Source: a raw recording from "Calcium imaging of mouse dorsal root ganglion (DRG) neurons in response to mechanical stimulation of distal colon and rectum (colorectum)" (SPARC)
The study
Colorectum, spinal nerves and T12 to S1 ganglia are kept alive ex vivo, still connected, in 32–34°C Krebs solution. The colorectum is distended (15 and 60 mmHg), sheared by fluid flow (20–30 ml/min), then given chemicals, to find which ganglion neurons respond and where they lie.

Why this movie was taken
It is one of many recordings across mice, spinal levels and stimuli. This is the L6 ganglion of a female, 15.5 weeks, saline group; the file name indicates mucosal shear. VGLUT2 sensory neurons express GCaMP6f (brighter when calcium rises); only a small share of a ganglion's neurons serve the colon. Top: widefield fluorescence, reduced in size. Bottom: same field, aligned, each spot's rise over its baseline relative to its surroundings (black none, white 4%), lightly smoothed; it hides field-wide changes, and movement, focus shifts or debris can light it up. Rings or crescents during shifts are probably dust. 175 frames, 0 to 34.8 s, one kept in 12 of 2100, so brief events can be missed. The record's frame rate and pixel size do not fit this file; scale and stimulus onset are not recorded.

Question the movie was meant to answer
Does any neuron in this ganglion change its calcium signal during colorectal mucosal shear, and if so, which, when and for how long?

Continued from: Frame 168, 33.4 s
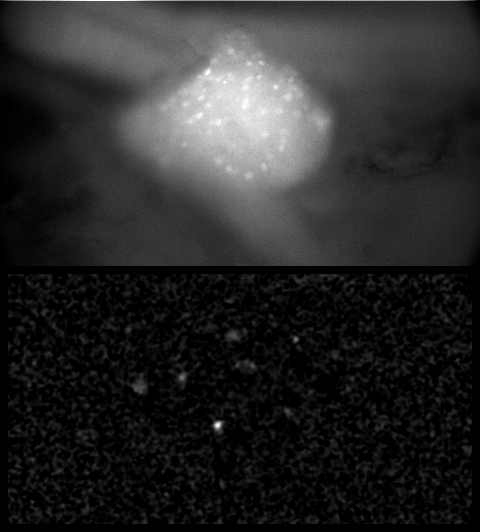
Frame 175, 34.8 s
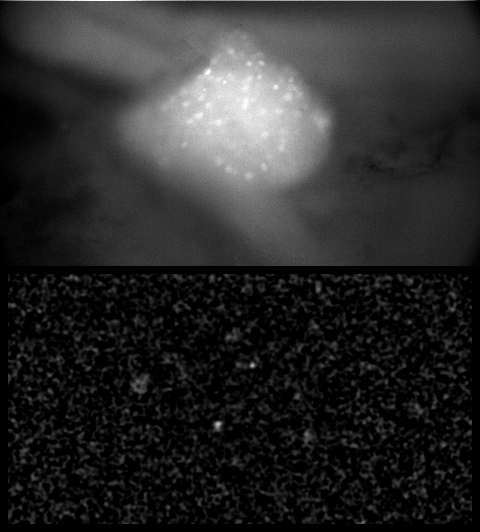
The margin neuron begins to lose calcium as the recording ends. Its signal falls by about 30% between 33.4 and 34.8 s, in place, and stays well above baseline. Slower spiking would let the pumps gain on entry; the partial fall is slower than GCaMP6f would show if firing had stopped outright. The last frame's grainier background makes its exact level uncertain.

Elsewhere the outer upper-flank neuron and the tapered-side neuron clear their last pulses, each over about a second. The neuron near the centre clears by 34.0 s and fires again at 34.6–34.8 s, rising steeply at the same place as before, so it is a repeat discharge and not a sign of movement.

The movie therefore shows many active neurons rather than one. Most fire single pulses or slow trains at low rates, before, during and after the probable flow period. The margin neuron has the largest lasting change, raised from about 27.2 s to the end, but it starts after flow has probably stopped. The deeper neuron, active mainly from 6.6 to about 28.5 s, is the best match to flow in time. Neither can be called shear-evoked from this recording alone.

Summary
DRG neurons carry spikes from peripheral endings to the spinal cord. Spikes that invade the cell body open calcium channels and brighten GCaMP6f; pumps clear the calcium over 1–2 s, so single spikes show as pulses and faster firing as a plateau (PMC6513768).

About twenty sites in this ganglion changed their signal, while most visible cell bodies did not. Many gave pulses with a quick rise and slower fall, again and again in one place. A small neuron near the narrow upper end pulsed every 1–4 s throughout, and two upper-flank neurons fired about every 1–2 s for long stretches. The sites changed independently, with the ganglion almost still, so movement or refocusing cannot explain most of them.

Slower signals also occurred. A flank neuron was raised from the start and declined from 7 to 11.5 s, with weaker pulses until about 18 s. A mid-ganglion cell rose from about 4.4 s, held until 18 s and faded by 24 s; a source beside it peaked near 23.2 s. A margin neuron rose from 27.2 s, peaked near 31 s and was still raised at the end.

The whole field stepped at 4.4–4.6 s and back at 26.4–26.6 s, by about a tenth of a cell body's width. Two other shear recordings of this ganglion show similar pairs 22 s apart, and two distension recordings show none, so the pair probably marks flow on and off.

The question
Yes for calcium changes, undecided for shear. If the steps mark flow, the deeper neuron fits best: silent until 6.6 s, about 2 s after flow onset, it fired roughly every 1–2 s until about 28 s, stopping within 2 s of flow end. It fired once more at 32.4 s, and its site is also active in distension recordings, so it may be spontaneously active or respond to both stimuli. The mid-ganglion plateau began near flow onset but ended before flow did, and it shows no separate pulses.

The largest lasting change, in the margin neuron, began 0.6–0.8 s after the probable end of flow and lasted more than 7 s without full recovery. It coincides with a cell body and its neighbours did not brighten, so it is probably real calcium, but it is not a response during shear. The flank neuron was active before flow. Flow timing is inferred and only one trial is shown, so no neuron can be called shear-sensitive from this movie.

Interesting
1. Many neurons fired slowly without an obvious stimulus. They may be spontaneously active, tonically driven by the gut or other tissue, or disturbed by dissection. I am confident these are calcium pulses, less so of their origin. A long recording without flow, then lidocaine on the nerve, which silenced spontaneous firing and showed true baseline in lumbar DRG (PMC11017743), would separate activity arriving from the periphery from activity born in the ganglion.

2. The margin neuron switched on just after the probable end of flow. It might be an off-response, a response to gut movement after flow, or coincidence. It was not raised at the matching time in two other shear recordings, although those may be at other depths, so coincidence is a real possibility. Repeated, varied flow durations with recorded valve signals and colon pressure would test it.

3. A neuron near the narrow upper end fired briefly near 1 s here but strongly for many seconds in two distension recordings. It may be a stretch-sensitive afferent that shear barely drives; this is a guess until pressure steps are aligned with its trace. Graded distension and flow in the same focal plane, repeated several times, would classify it.

